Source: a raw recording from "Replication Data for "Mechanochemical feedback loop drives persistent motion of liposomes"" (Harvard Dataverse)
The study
A cell-free reconstitution. Purified E. coli MinD (an ATPase that binds membranes with ATP) and MinE (which stimulates its ATP hydrolysis and release) are combined with cell-sized liposomes on a negatively charged supported lipid bilayer. Recordings vary buffer salts, lipid phase separation and MinE tag position.

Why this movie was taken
It is one of several single-liposome crops of run 3739, with His-tagged MinE, phase-separated liposomes (DOPC/DOPG/DSPC/cholesterol), 0 mM MgCl2 and 150 mM KCl. Columns, left to right: mCherry-MinD (magenta), Atto488-MinE (green), Atto655-PE lipid (grey; labels the disordered phase, so ordered domains are dark). Rows: top, view from above at bilayer level (mean of 2-3 planes); middle, from above, maximum projection of planes from about 2 µm higher; bottom, x-z maximum projection, bilayer side down. Confocal, 84 frames, 170 s apart, 0 to 235.8 min; 0.052 µm/pixel after 3x enlargement; z step 0.65 µm, taken from another crop. No clock or scale bar is printed. Time of protein addition is unknown. Images are lightly smoothed; contrast is fixed per panel, so brightness cannot be compared between panels, and bright objects clip.
Question the movie was meant to answer (inferred; not stated for this crop): how are MinD, MinE and the lipid dye distributed on liposome and bilayer over time, and does the liposome's position, shape or domain arrangement change or stay the same?

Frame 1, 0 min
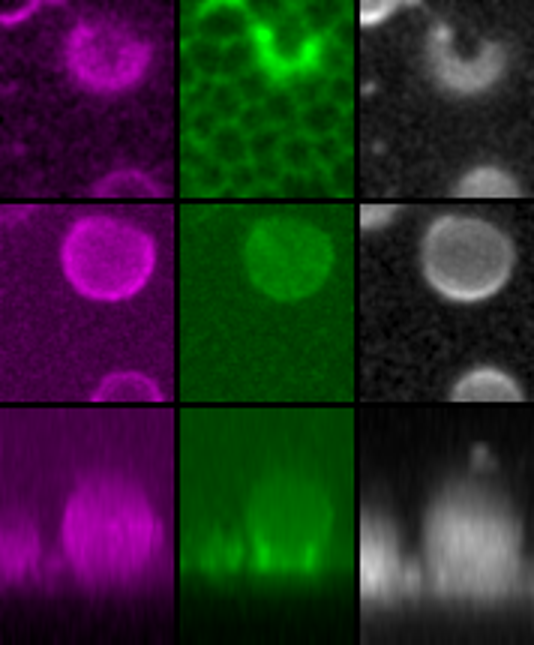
This is a cell-free version of the E. coli Min system, in which purified MinD and MinE act on a phase-separated liposome resting on a supported bilayer. MinD-ATP binds the membrane and recruits MinE, which triggers ATP hydrolysis and releases MinD; rebinding after nucleotide exchange, coupled to diffusion, makes patterns. In cells these pole-to-pole oscillations place the division site. Here the question is whether the reaction, on bilayer and liposome, moves, reshapes or reorganises a liposome.

The reaction is already patterned. On the bilayer, MinE forms a mesh around depleted patches roughly 1.5 µm apart, while MinD is faint there. Stationary patterns are known from other work with His-tagged MinE [PMC8155659], but one frame cannot show whether this one moves. The liposome, just under 5 µm wide, carries MinD around its upper circumference. Near its base the lipid dye forms a crescent around a dark notch, probably an ordered domain that excludes the dye, though a gap at the contact zone is possible. MinE concentrates along the notch's edge, and the side view confirms this enrichment is basal. Higher up, MinE fills the liposome's outline evenly, brighter than the surrounding solution and without MinD's clear rim, so much of it is probably in the lumen. Other liposomes of this run have MinE-dark lumens, so this one may have taken up protein.

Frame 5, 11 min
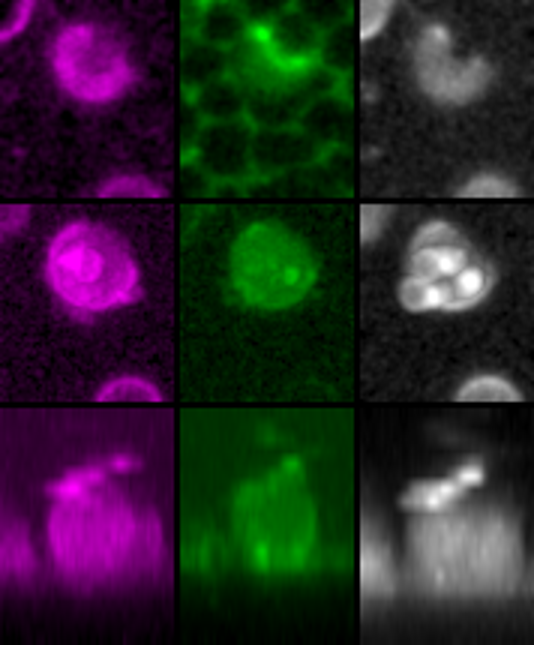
The Min reaction is still reorganising, and the liposome has begun to move. The MinE mesh stays fine until about 6 min, then coarsens, its depleted patches widening from about 1.5 to 2-3 µm, so it is not yet stationary. MinD and MinE signal in the surrounding solution also falls while the liposome stays bright, probably because protein is still moving onto membranes, although bleaching could contribute.

The liposome shifts about 1 µm, slowly at first and fastest after 9 min. The MinE-rich notch edge beneath it holds its place, so this is not stage drift; a neighbouring liposome shifts less than 0.5 µm and in a different direction. The lipid notch stays nearly put, so it now opens on the liposome's trailing side. MinE still lines it, but less along one arm. An uneven MinE attachment might bias the motion; that is a guess.

At 11 min, bright lipid blobs appear on top. Their slanted track, and their different positions in the MinD, MinE and lipid channels, suggest one or a few vesicles drifting past during scanning, rather than budding.

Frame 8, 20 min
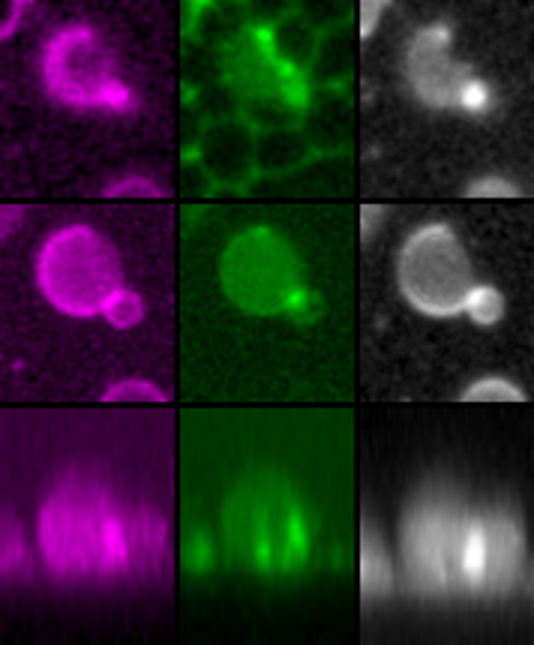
The liposome has captured a second vesicle, and MinE probably helps hold the two membranes together. By 14 min a vesicle about 2 µm wide sits against its flank, probably the one drifting overhead at 11 min, so at least one did dock. It settles toward the bilayer by 17 min, and the two outlines stay separate, so there is no sign of fusion. MinE is brightest where they touch, but the lipid dye is bright there too, so overlapping membranes explain part of this.

The liposome keeps moving away from its notch, a further 0.5-0.8 µm. Its basal MinE straightens into a band from the unmoved upper end to the docked vesicle, while the notch widens, suggesting pivoting about that end. Higher up, dim MinD and even MinE signal extend beyond the edge of the dye, so the body of the liposome continues there behind closed membrane, favouring an ordered domain over a gap. MinD makes no clear rim on that part, perhaps because anionic DOPG favours the disordered phase; the signal there is probably mostly protein inside the liposome.

Mesh patches away from the liposome largely hold their places, so coarsening has slowed.

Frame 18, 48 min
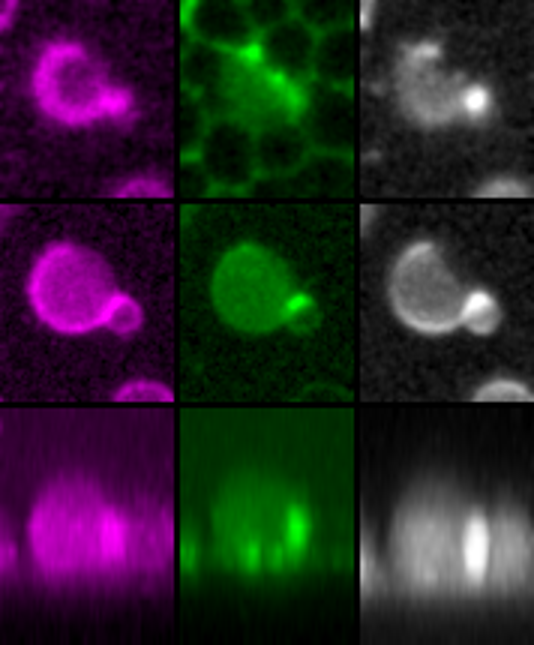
The liposome is now swinging around its docked vesicle rather than gliding freely. Its centre moves about 1 µm, with nearly half of that between 43 and 48 min, while the vesicle shifts less than 0.5 µm and their spacing hardly changes. The vesicle probably acts as a tether: their MinE-rich contact has lengthened, and both outlines remain separate. The opposite end of the basal MinE band now travels with the liposome, so the pivot suggested at 20 min no longer holds.

Higher up, the dye-free sector on the trailing side has become larger and sharper. Even MinE signal and dim MinD signal still fill it, but MinD draws no rim there, as expected if ordered membrane encloses protein in the lumen while binding little MinD itself. The liposome may be rolling, lifting this domain from its base, although domains could also be merging.

On the bilayer, a MinE-depleted patch expands into vacated ground, while mesh patches farther away largely persist. From about 37 to 45 min a small vesicle on the liposome's upper surface travels along the domain's edge toward the docked vesicle; it is gone by 48 min.

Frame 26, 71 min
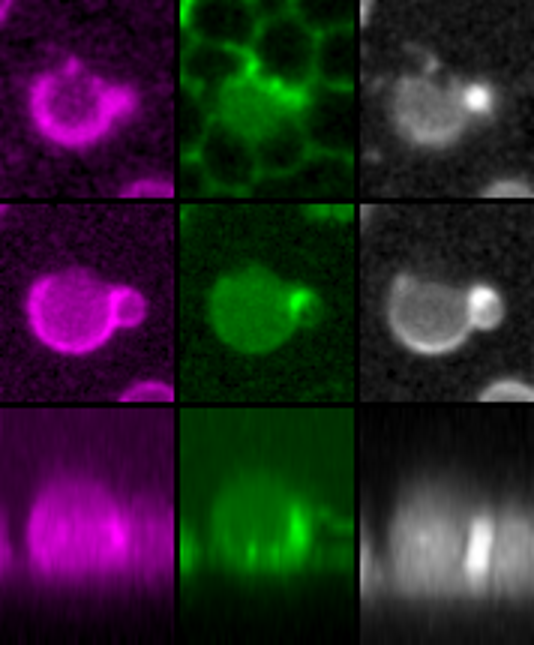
The liposome keeps swinging around its docked vesicle, and part of its base now seems to be stuck behind it. The liposome's centre moves about 1.2 µm at a fairly steady pace, while the vesicle's foot stays within about 0.1-0.2 µm, its upper part shifts about 0.5 µm, and the two stay in contact. Higher up, the edge of the dye-free domain turns in the same sense as the liposome-vesicle axis, which rotates by roughly 30°, so much of the domain's apparent movement is in-plane rotation of the pair, which weakens my rolling suggestion.

At bilayer level, the lipid arm beside the notch thins to a neck by 63 min and then to a short, hooked strand that carries MinD and meets a bright MinE node. The liposome is probably drawing out adherent membrane as a tether, or leaving a scrap on the bilayer. That end of the MinE band therefore lags, rather than simply travelling along as I said at 48 min.

Most mesh patches persist, so liposome motion continues over a nearly stationary pattern.

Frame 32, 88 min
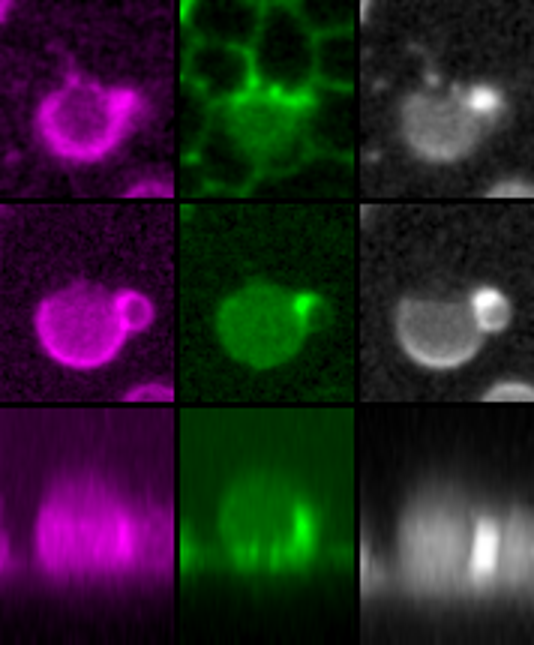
The liposome keeps swinging around its docked vesicle while drawing out the membrane it left behind. Its centre moves about 0.9 µm at nearly the earlier pace, against roughly 0.3 µm for the vesicle, and the two stay in contact. The liposome-vesicle axis and the edge of the dye-free domain turn in the same sense by similar angles, roughly 10-15°, which further supports in-plane rotation over rolling.

The strand near the notch now looks more like a tether than an abandoned scrap: its near end, a lipid- and MinD-bearing spot, follows the liposome by about 0.75 µm, while its faint far end stays by the same mesh region. The strand is probably anchored at that far end, though a break too thin to resolve cannot be excluded.

Basal MinE straightens into a beaded band along the trailing edge, with small lipid spots beside it, perhaps residual adhesion points. Most mesh patches persist, so no travelling wave is seen carrying the liposome; what drives it remains unclear.

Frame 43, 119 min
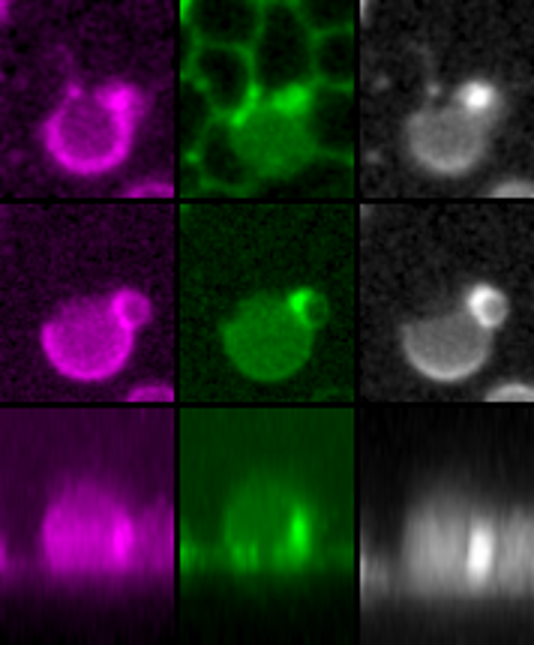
The liposome is still swinging around its docked vesicle, but at about half its earlier pace or less. Its centre moves about 0.7 µm in 31 min, while the vesicle shifts only about 0.2 µm. Their axis and the edge of the dye-free domain turn together by roughly 15°, with little change in spacing, so the pair still behaves as one nearly rigid body.

The strand now looks even more like an anchored tether. Its near end, which carries MinD, follows the liposome by another 0.6 µm or so, its far end stays put, and faint lipid still joins them. Drag from this tether might contribute to the slowing, but that is a guess.

Basal MinE has separated from a continuous beaded band into two main clusters, one near the tether side and one at the docked vesicle. A small lipid spot between them disappears, suggesting that intermediate adhesions were released. MinE-depleted ground expands behind the liposome, while more distant mesh patches persist, so slow movement continues without a visible travelling wave.

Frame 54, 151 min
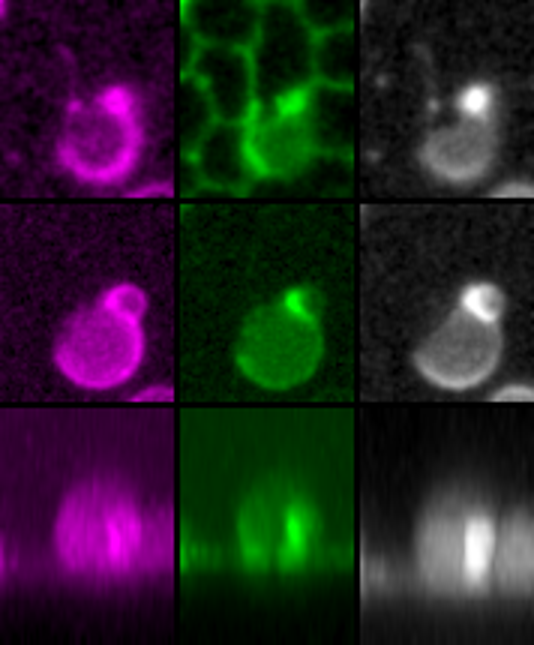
The liposome keeps swinging around its docked vesicle at about the pace of the previous half hour, while MinE gathers along its trailing flank. Its centre moves about 0.7 µm, the vesicle's foot about 0.2 µm and its upper part about 0.5 µm. The liposome-vesicle axis and the edge of the dye-free domain turn together by roughly 20-25°, so the pair still rotates nearly as one body.

The MinD-bearing near end of the strand follows by another 0.8 µm, while the far end stays anchored. The tether therefore lengthens without further slowing of the liposome, which gives no support to my guess that its drag was the brake.

From about 125 min, basal MinE spreads from the tether-side cluster into a crescent along the trailing edge, where MinD's rim weakens and the lipid notch reopens. MinE may be binding exposed membrane there, or the bilayer mesh may be building a wall against the liposome; the two overlap. The MinE-depleted patch behind it widens, but distant mesh patches persist.

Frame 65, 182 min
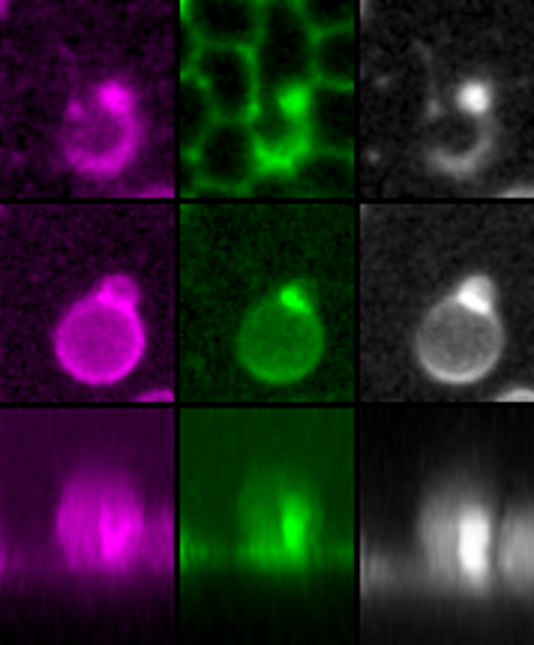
The liposome has nearly stopped swinging, and its ordered domain has moved from the trailing flank to the base. The centre shifts only about 0.2-0.3 µm by about 165 min, then drifts about 0.4 µm toward the docked vesicle, and the tether's near end barely moves. Between about 156 and 170 min the dye-free sector higher up closes into a complete rim, while a dark area spreads under the base, leaving lipid as a crescent on the far side. Lifting of the base alone would not close that upper rim. The liposome has therefore probably rolled, or the domain has slid through its fluid membrane. My earlier preference for purely in-plane rotation does not hold here.

Basal MinE sweeps with the domain edge from the trailing flank to the opposite rim, which argues against a fixed bilayer wall. Whether MinE drives this turn or follows it is unclear. Higher up, MinE begins to outline the rim while its signal across the interior fades, so more of it is probably now on the membrane. The docked vesicle's upper part shifts roughly 0.8 µm while its base barely moves, so it probably tilts. Distant mesh patches persist.

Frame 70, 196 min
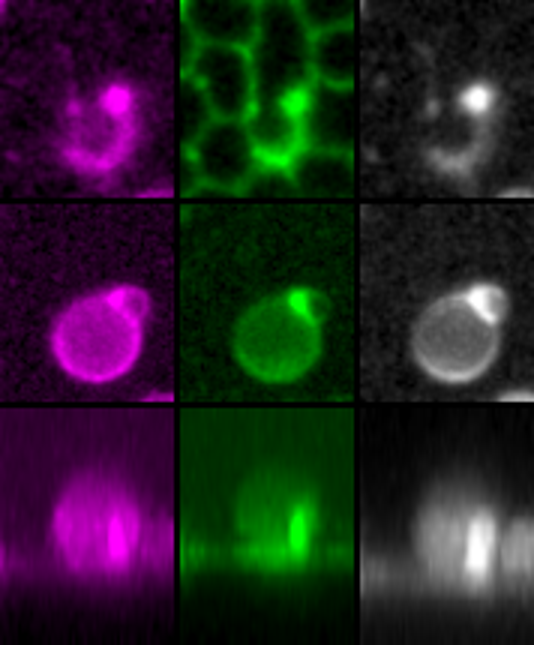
The docked vesicle abruptly reorients around its contact with the liposome, while the liposome itself stays almost parked. Between 185 and 188 min the vesicle's upper part swings about 1 µm along the liposome's flank, turning their axis by roughly 20°, then only jitters, whereas its base shifts about 0.2 µm and the liposome's centre about 0.1 µm. The vesicle is therefore probably held at its foot and free to tilt; a jump within one frame interval suggests release of a local adhesion rather than steady pulling. MinE still marks the membrane between two separate lumens, so the vesicle remains docked without visible fusion.

At the base, MinE strengthens along the flank below the vesicle, joining the contact to the far-side crescent. The lipid dye there hardly changes, neither fading further nor recovering, so the ordered domain has probably stopped spreading while MinE keeps collecting at its edge. The upper rim stays complete, so the domain has not turned back. The tether's near end and the mesh hold still, which argues against a travelling wave driving the swing.

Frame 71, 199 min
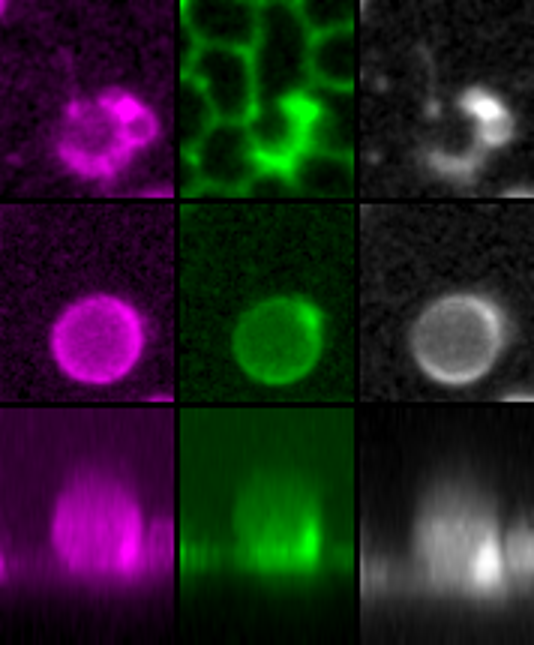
The docked vesicle has dropped down the liposome's flank to the bilayer, all within one frame interval. Its outline leaves the upper planes and appears at the base about 1.4 µm further along the flank, while the side view shows its bright lipid sinking. MinD outlines a distinct small lumen there, so the vesicle has neither fused nor detached. The liposome's centre barely moves and its upper rim stays complete, so the vesicle moved relative to the liposome.

The bright foot shifts less, about 0.7 µm, supporting the idea of a vesicle hinged near its base; it is probably not rigidly fixed. An upper adhesion may have let go, with weight or attraction to the bilayer pulling the vesicle down. MinE stays strongest along the shared flank rather than the vesicle's outer side, and its upper patch weakens and shifts as the contact moves down.

The dark basal domain, tether end and mesh persist, so this is a local rearrangement.

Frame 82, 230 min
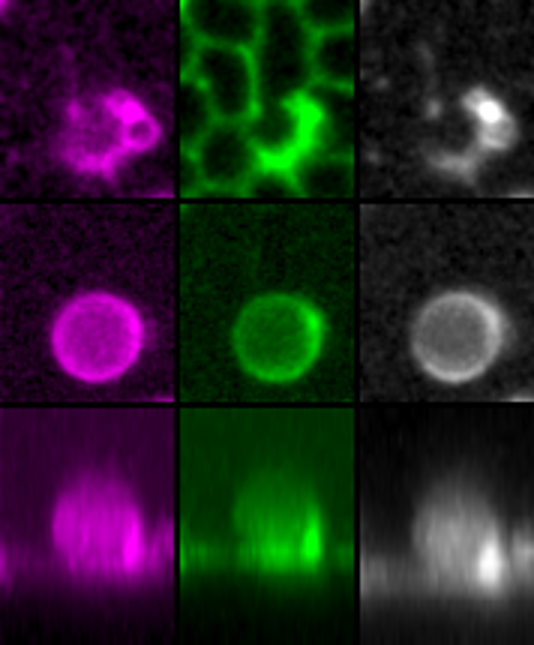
The liposome and its docked vesicle have settled into an almost stationary state. Over 31 min the liposome's centre and the vesicle's small lumen each shift no more than about 0.2 µm, and the tether's near end stays put. The vesicle's drop at 199 min was therefore a step to a more stable position, not the start of renewed swinging. MinD still outlines its lumen separately, so there is no sign of fusion.

MinE keeps redistributing: its compact patch higher on the shared flank gradually lengthens downward, joining the basal band, which itself brightens by about a fifth to a third. The membrane contact may be zipping up, or MinE may simply be filling it. MinE also draws a clearer upper rim while its signal inside that rim declines, as if protein from the lumen were settling onto the membrane, although exchange with the solution or bleaching could contribute.

At the base, MinD and the lipid crescent keep nearly the same brightness, so the ordered domain is no longer spreading and only MinE is still building up. Mesh patches persist, so the bilayer pattern remains nearly stationary.

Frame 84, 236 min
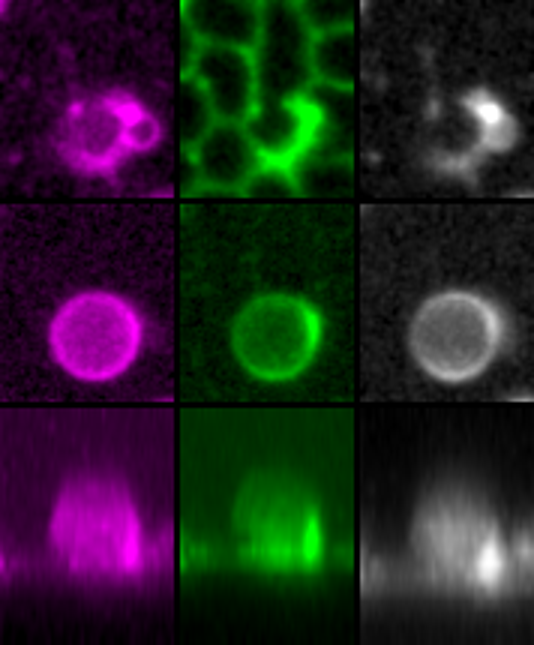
The liposome and its docked vesicle end the recording almost parked. The liposome's upper body and the vesicle's small lumen shift only about 0.1-0.3 µm, in roughly opposite directions, which is close to the usual jitter and too little to call separation. MinD still outlines the small lumen, so the vesicle remains docked without visible fusion.

MinE's patch on the upper shared flank is a little longer than at 230 min, continuing the slow filling or zipping of that contact. At the base, the dark centre and the far-side lipid crescent hardly change. This fits an ordered domain that continues to occupy the base. MinD's spot at the tether's near end also stays in place.

The bilayer mesh hardly changes. A nearly stationary pattern thus accompanied both the earlier swinging and this final rest, so the mesh alone does not explain why motion stopped; adhesion at the base and docked vesicle probably contributes.

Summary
MinD-ATP binds membranes and recruits MinE, which stimulates hydrolysis and MinD release; repeated binding and diffusion build patterns. Here the bilayer's MinE mesh coarsened early, then changed only slowly from about 20 min, without a visible travelling wave. The liposome, nearly 5 µm wide, began moving within 11 min and captured a smaller vesicle by 14 min. It then swung around that vesicle, whose foot stayed almost fixed, drawing out a probable membrane tether from about 63 min. Its centre ended about 4 µm from its start, with most travel before 119 min. From about 156 to 170 min, the dye-free, probably ordered domain left the trailing flank and the base darkened, as the liposome rolled or the domain slid. The liposome then nearly stopped. The docked vesicle swung at 188 min and dropped to the bilayer at 199 min, without visible fusion. MinE accumulated at the vesicle contact and along the far basal rim until 236 min.

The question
The movie answers the descriptive question well, but the cause of motion not at all. MinD outlines the docked vesicle and the dye-labelled part of the liposome, but draws no clear rim on the dye-free sector. MinE forms the mesh, concentrates at the base and contact (48, 119, 236 min), and at first fills the liposome evenly, probably in its lumen, before a clear rim appears late. The dye marks the rim except for a dark sector, open at 48 and 119 min and closed at 196. Position changes greatly until about 151 min, then little; overall size and roundness change little. The domain arrangement clearly shifts, although rolling and sliding remain unresolved. A neighbouring liposome also drifts about 2.5 µm while the mesh holds still, so stage drift is excluded. Without a Min-free control, Min-driven motion cannot be separated from other forces.

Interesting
1. MinE stays concentrated where the two vesicles touch (17-236 min). It might bridge membranes, perhaps aided by its tag. The enrichment is fairly certain, but bridging is a guess because overlapping membranes add signal, and KCl itself can promote adhesion between lipid membranes [PMC7986748]. Test it with untagged or membrane-binding-deficient MinE, normalising to lipid signal, and FRAP.

2. The lipid strand's near end followed the liposome by about 2 µm while its far end stayed put (71-151 min). This suggests a tether anchored by adhesion. I am moderately sure, as its middle is barely resolved. Faster, higher-resolution imaging and laser cutting would test it: a tether under tension should recoil, and the liposome might move.

3. Arrest coincided with the domain apparently reaching the base (156-182 min). Ordered membrane might adhere differently, or the liposome might simply have rolled into a stable position. The coincidence is clear, but a causal link is weakly supported by one liposome. Surface-bound beads would separate rolling from sliding; comparing many phase-separated and uniform liposomes would test whether domain position affects stopping.

